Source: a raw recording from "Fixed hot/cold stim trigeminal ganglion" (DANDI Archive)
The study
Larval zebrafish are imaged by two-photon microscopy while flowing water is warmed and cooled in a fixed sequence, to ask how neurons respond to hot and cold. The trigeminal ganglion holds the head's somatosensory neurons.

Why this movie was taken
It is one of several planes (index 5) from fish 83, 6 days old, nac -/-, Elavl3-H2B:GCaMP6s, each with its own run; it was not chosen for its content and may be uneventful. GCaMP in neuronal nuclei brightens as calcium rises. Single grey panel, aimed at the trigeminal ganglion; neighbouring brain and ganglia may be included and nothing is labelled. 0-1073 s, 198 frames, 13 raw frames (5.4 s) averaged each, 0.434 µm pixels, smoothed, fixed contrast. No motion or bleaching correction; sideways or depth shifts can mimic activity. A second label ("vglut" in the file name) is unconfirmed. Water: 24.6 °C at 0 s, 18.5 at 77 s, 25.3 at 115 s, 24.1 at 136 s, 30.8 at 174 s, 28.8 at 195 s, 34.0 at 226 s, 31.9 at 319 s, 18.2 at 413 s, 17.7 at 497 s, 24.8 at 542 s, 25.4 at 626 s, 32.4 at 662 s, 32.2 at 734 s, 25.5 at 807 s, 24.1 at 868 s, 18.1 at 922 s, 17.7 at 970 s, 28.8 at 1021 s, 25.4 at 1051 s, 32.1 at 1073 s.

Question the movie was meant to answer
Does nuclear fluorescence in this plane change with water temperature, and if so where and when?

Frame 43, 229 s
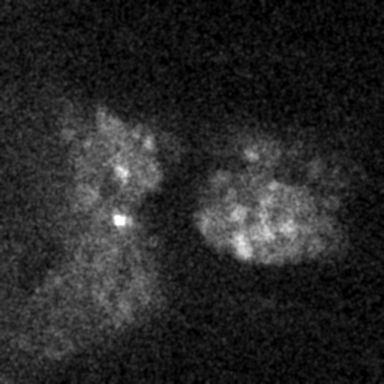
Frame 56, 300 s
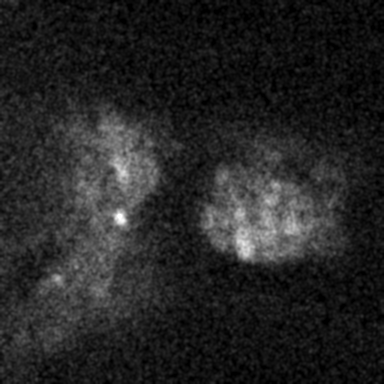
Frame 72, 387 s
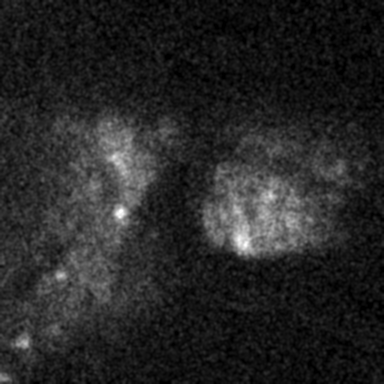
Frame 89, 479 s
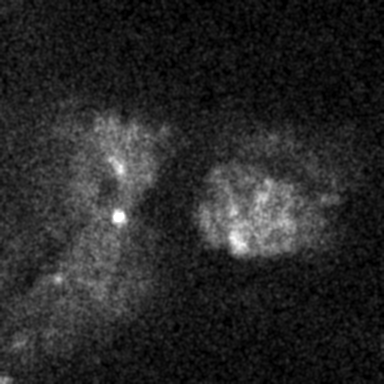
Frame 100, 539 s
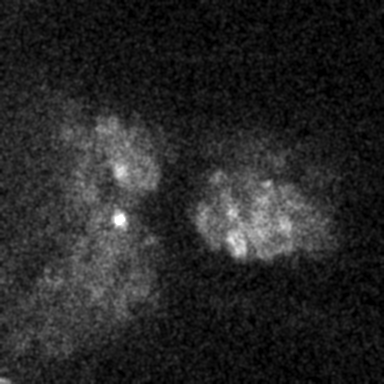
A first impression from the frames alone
Neighbouring cells respond to cooling and mostly adapt in sustained cold. These cells stand out at 387-425 s as the water reaches 18 °C, mostly fade by 479 s with the water still cold, and brighten again at 915-948 s. By the notes, signal is about 1.7-1.8 times that of similar slices at mild temperature. Recurrence at each main cooling with loss during the hold suggests sensitivity to falling temperature. The second cell group may not be the trigeminal ganglion. If it is the anterior lateral line ganglion, cooling responses there would be unexpected for a flow-sensing organ, and a change in flow when the water is switched becomes a rival stimulus (inference).

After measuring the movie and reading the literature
Cells beside fish head ganglion brighten during cooling
In a young zebrafish, a band of nerve cells next to a head sensory cluster brightens when the water is cooled to 18 °C and mostly fades while it stays cold; image drift does not explain this, but many of these cells also brighten somewhat in hot water and their ganglion is unknown.

Two tests that would settle the cause cannot be run here: flow at constant temperature, and a calcium-insensitive label. One result also came out against a simple cold-cell reading: 24 of 38 band detections brighten above 0.4 in hot water too.

What is seen is firm. Faint nuclei beside a packed ganglion brighten as water cools from about 30 to 18 °C, mostly fade during the cold hold, and return in the last cooling. Four of four measured cells do this. In plane 5 the first brief cooling gives no rise beyond the drift null.

Tissue slides and changes depth with temperature, so drift was the main rival. Comparing each frame with others of the same apparent depth, at least 60 s away and outside the cold ramps, all four cells exceed their own null maximum in both long coolings. An earlier version of this control let hot frames match themselves; corrected, it no longer shows that the hot-phase rise is drift, because hot frames have poor matches. Each movie is a single optical section, and 5.4 s averaging cannot make a rise lasting about 100 s.

Choosing cells only on the last cooling and testing them on the main one avoids circular selection. In four planes of this fish, 38 of 44 band detections rise again, 32 of those 38 lose more than half by the end of the hold, and 1 of 38 rises during warming at 640-700 s. In fish 45 18 of 23 rise again, but only 9 of 18 fade by half. Fish 60 gives 5 of 24 and a masking event, so two of three fish agree. Planes overlap, so detections are not unique cells.

Whether these cells follow falling temperature or low temperature is open. In the 30-25 °C cooling, 21 of 38 give under a quarter of their main response, 2 give over half, and the rest lie between. Choosing cells by hot-phase brightness instead still gave 31 of 61 that rise in the main cold ramp in this fish, so hot and cold responses, or residual drift, overlap.

Ganglion identity is untested. Trigeminal and anterior lateral line ganglia are neighbours, and published trigeminal neurons ignored water jets while two lateral line neurons responded.

The nearest opened paper shows adapting and graded cold neurons in mouse dorsal root ganglia with thresholds of 25-10 °C. What remains new is a similar response in a zebrafish cranial ganglion band in two fish: an expected kind of finding, which these recordings were made to look for.

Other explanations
1. Drift as sole cause in plane 5 (0.07). For: drift tracks temperature, hot-phase rise may be drift. Against: 4 of 4 cells exceed the depth-matched null in both long ramps; same positions respond in focused planes.
2. Flow or valve change (0.15). For: flow not recorded; the band may be lateral line. Against: 1 of 38 rises with 640-700 s warming; the rise follows the 76 s ramp. A flow change unique to the cold line is not excluded, and constant-flow or isothermal-flow tests do not exist here.
3. Arousal or movement-linked firing (0.07). For: hot-phase rise in 24 of 38, field-wide event in fish 60. Against: repeats in separate runs. Behaviour not recorded.
4. Response to temperature change of either sign, or to both hot and cold, rather than cold alone (about 0.35, compatible with real activity). For: 24 of 38 hot, 31 of 61 sham. Against: 1 of 38 at 640-700 s warming; fish 45 hot 4 of 18, sham 0 of 7. Drift in the hot phase could also make it.
5. Temperature dependence of GCaMP brightness (0.03): packed cluster about flat and signal fades at constant cold.

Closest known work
Nearest opened: PMC6397562 (opened, passages). Same: sensory neurons imaged with GCaMP, thresholds mostly 25-10 °C, adapting and graded types. Differs: mouse dorsal root ganglion, fast steps. Left as new: comparable cold responses, mostly adapting, in a cranial ganglion band of larval zebrafish (two fish).
PMC10423815 (opened, passages): calcium imaging of larval zebrafish trigeminal and anterior lateral line neurons, which lie close together between eye and ear capsule; touch and water jets; in the passages read, temperature was not a stimulus. No trigeminal and two lateral line neurons responded to jets.
PMC9408333 (opened, passages): gluk2 mutant zebrafish larvae deficient under cold; says fish use thermal receptors in trigeminal neurons and zebrafish GluK2 activates at 18 °C or below. No neuron imaging in the passages read.
PMC8996001 and PMC5025543 (opened, passages): cooling effects on larvae; no ganglion cold recordings in the passages read.
Haesemeyer et al. 2018 is seen only as a reference in PMC10423815; not opened, a lead.

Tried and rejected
First registration script failed on a library argument, rerun in a check. My first depth control allowed self-matching of hot frames; repeated with 60 s exclusion, which kept the cold result and withdrew the claim that depth explains the hot rise. Pure cooling-rate coding: residual vs rate r=0.37, below the circular-shift maximum 0.42 (2.7% of shifts as large); vs cold level 0.63 against 0.46; I had read this as ruling out rate, but the per-cell counts are mixed, so it is left open. Cells in a check were chosen on the main ramp and are biased upward; a check removes that by choosing on the last ramp. In a check 'band' is a crude x split and for fish 45 means all cells. Projection/averaging: each movie is one optical section, no projection; 5.4 s averaging and 1.2 px smoothing blur but cannot create a rise lasting about 100 s. No motion correction was applied to the movie, so residual local drift remains possible.

